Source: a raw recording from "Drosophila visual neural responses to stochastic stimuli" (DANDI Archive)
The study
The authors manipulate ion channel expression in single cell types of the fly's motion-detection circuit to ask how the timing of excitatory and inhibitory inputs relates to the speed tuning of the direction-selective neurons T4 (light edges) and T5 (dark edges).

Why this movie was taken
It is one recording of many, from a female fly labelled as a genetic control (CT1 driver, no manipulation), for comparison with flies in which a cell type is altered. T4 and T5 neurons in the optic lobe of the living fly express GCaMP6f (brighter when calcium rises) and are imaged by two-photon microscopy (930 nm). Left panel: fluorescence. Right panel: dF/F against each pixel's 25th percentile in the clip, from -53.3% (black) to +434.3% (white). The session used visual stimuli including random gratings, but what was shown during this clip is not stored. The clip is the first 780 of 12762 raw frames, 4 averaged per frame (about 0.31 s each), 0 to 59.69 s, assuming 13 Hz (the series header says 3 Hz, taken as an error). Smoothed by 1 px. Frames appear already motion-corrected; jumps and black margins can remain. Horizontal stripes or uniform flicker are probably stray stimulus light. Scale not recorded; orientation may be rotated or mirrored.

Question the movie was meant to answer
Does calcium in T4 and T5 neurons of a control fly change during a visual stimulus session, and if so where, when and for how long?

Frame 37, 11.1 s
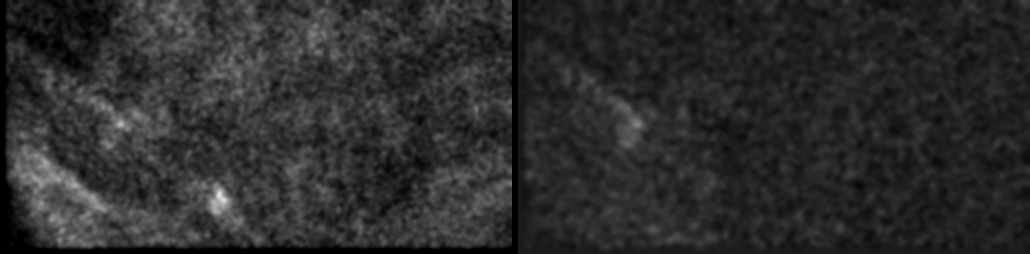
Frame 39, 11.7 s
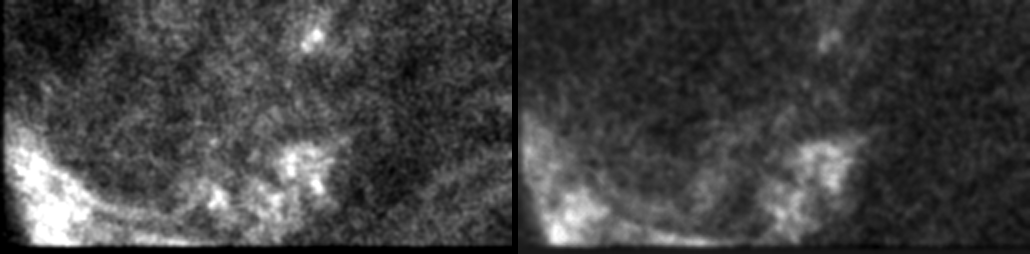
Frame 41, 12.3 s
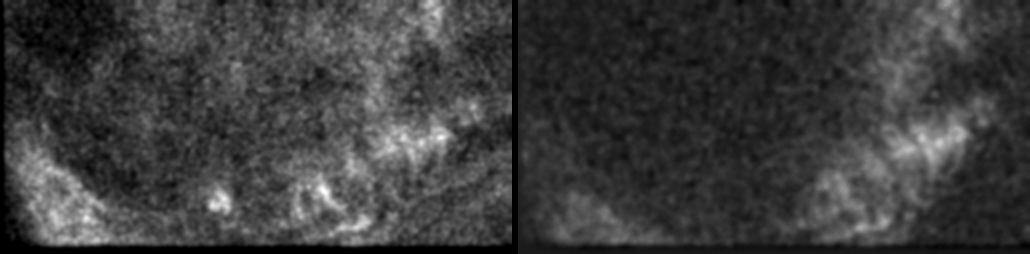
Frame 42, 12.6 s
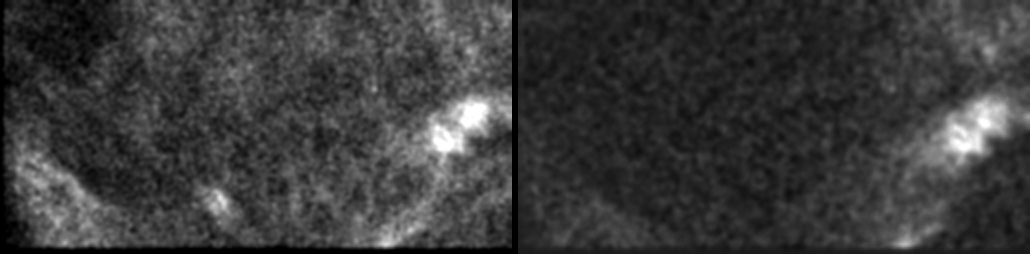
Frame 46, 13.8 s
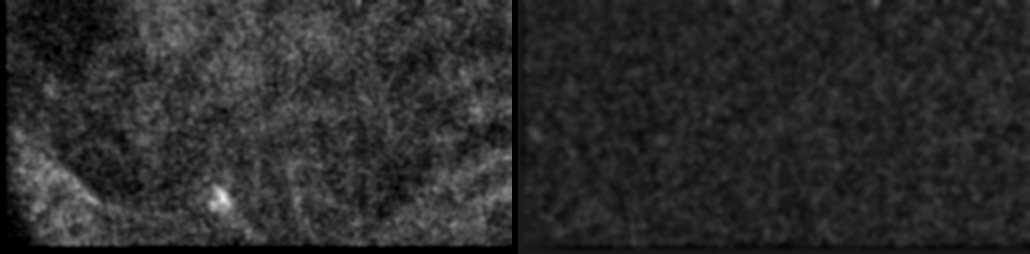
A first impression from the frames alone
Early flash at about 9, 33 and 58 s, spaced about 24 s, before or at the start of the strong episodes. Frames: the fibre is raised near 9.2, 33.2 and 57.8 s, intervals of roughly 24 s, and the bands show early rises near 8.3-8.9, faintly near 32.3-32.6, and at 57.2 s. These two places are far apart, with most tissue between them quiet, and no comparable fibre flash is reported with the weak fronts near 24 and 45 s. Inference: this may be a response to a stimulus appearing, or to a wide-field luminance step, that occurs with only one of two stimulus types. It differs from the later ordered front. Alternatives are two receptive fields crossed together or another motion axis.

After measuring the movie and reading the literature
Early flash likely starts each bright-edge sweep
A nerve fibre and distant bands in a fly's motion-detecting brain region brightened three times, about 24 seconds apart, probably because a bright edge began to sweep the screen each time, with a dark edge in between.

First, what is missing: there is no stimulus log, no full-field flash control and only the opening minute, so cause is untested and a lasting 24-second rhythm cannot be claimed.

The flash itself is real. One thin fibre half-rises at 8.46, 32.69 and 57.22 s and reaches 0.6-1.5 dF/F above its surround (3 of 3 events). It is absent, within about one noise sd, in 2 of 2 weak episodes between, although another thin fibre close by lights at 23 s. Bands across the field rise at or slightly before it. The first reader's timing needs correcting: only the first flash clearly precedes an ordered front; at 33 s the front is already under way.

The other movies explain the rhythm. Six of six flies are active at the same times. Activity sweeps one way at about 12 and 24 s and back at about 34 and 46 s, with 23 of 24 signed correlations agreeing. A faint background light is higher in both putative bright holds than in the dark holds around them in 6 of 6 movies, cleanly uniform and additive in 837 and the main one. In 837 it ramps up over about 4 s from the time of the flash. The simplest reading is a bright edge, then a dark edge, the same pair reversed, and then another bright edge. Twenty-four seconds is the spacing of bright sweeps, not one repeated stimulus. This partly supports the reader: the flash in this fibre goes with one of two stimulus types, but a literal wide-field step is unlikely.

One test came out against a wider claim. Tissue chosen at 57-59 s rises at both earlier bright starts in 6 of 6 flies, more than in any dark window, but in 5 of 6 it also responds somewhere in the dark sweeps. 'Bright only' therefore holds for the main movie alone. The CT1 knockdown fly follows the same schedule; one fly says nothing about its effect.

Why this tissue fires at the start of sweeps in opposite directions is open. Receptive fields met early, or several cells pooled, are the ordinary answers. A non-directional response to brightening would be less expected, since control T4 and T5 are reported to hardly respond to full-field flashes (PMC13211874).

The source paper could not be opened. The nearest paper opened, PMC10522332, sorts T4 from T5 with light and dark edges, so an edge block at session start would be routine. Averaging and smoothing could blur the timing but not create the signal. This is mostly an ordinary evoked response. The useful by-product is a likely stimulus schedule read from stray light.

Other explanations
1. Literal wide-field luminance step (first reader's idea), about 10%. For: distant sites rise nearly together. Against: leaked light in 837 ramps from -24 at 8.2 s to +4 at 12.6 s, though only 1 movie shows this cleanly and a small step within it is not excluded; control T4/T5 hardly respond to full-field flashes (PMC13211874).
2. Non-directional response to brightening, about 10% (the novel case is a stricter form). For: tissue fires for opposite horizontal directions in 6 of 6. Against: the 32-34.5 s window overlaps the front, which can drive the same pixels, and regions pool several cells.
3. The same stimulus repeated every 24 s, under 5%: lateral order reverses (23 of 24 signs).
4. Spontaneous activity, under 2%: time-locked in 6 of 6.
5. Motion, focus or stray-light artefact for the fibre, under 3%. For: frames 111-113 are displaced. Against: 9 and 58 s have no such shift; signal exceeds the annulus.
6. Non-T4/T5 cells labelled by the driver, under 5%, not testable here.

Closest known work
Nearest: PMC10522332 (opened, passages). T4/T5 imaging with projector screens covering 270 degrees; regions sorted as T4 or T5 by light versus dark edges, following prior procedures. Same: edges of both contrasts would explain the alternation. Differs: no early flash in the passages read; it says filters keep stimulus light out, whereas a leak seems present here. Left as new: only an early response in one fibre and bands, with its cause unknown.
PMC13211874 (opened, passages): edges used to identify T4/T5; controls hardly respond to full-field flashes, but do when C2 or C3 is blocked. Differs: flashes, not sweep starts.
PMC5582866 (opened, passages): directional responses to ON and OFF edges; no onset response in passages read.
PMC8371135 (opened, passages): flashes drive the T5 input Tm9; not T4/T5.
PMC6917495 (opened, passages): T5 electrophysiology with local flashes and bars.
PMC5047565 (abstract only, not opened): T4/T5 terminals code direction by lobula plate layer.

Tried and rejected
NOT POSSIBLE: stimulus log; recurrence over the remaining recording; full-field flashes and stationary edges; single-neurite regions. 
CAME OUT AGAINST: a scan of whole dark-sweep windows, rather than only 20-22.6 s, found responses in the early tissue: 917 z 12.6 at 45.2 s, 373 z 6.9 at 45.8 s, 837 z 10.9 and 10.7, 210 z 14.9 and 22.6, 239 z 25.6 and 9.2. My earlier claim of bright-only responses was narrowed. Map match between 8-10 and 57-59 s is lower in 373 (0.43, null maximum 0.37) and in 837 equals the 32.6 s window (0.78 against 0.79); 239 matches 23.6 s at 0.47. Map match with 32.3 s is only 0.19-0.41 in 5 flies.
REJECTED METHODS: darkest pixels as light monitor (scatter); quiet-block estimate for ramp timing (noisy); whole-trace noise thresholds, which missed 917 and 837; selection and test in the same window (circular). The dip at 34.2 s is not a double peak; frames are displaced.

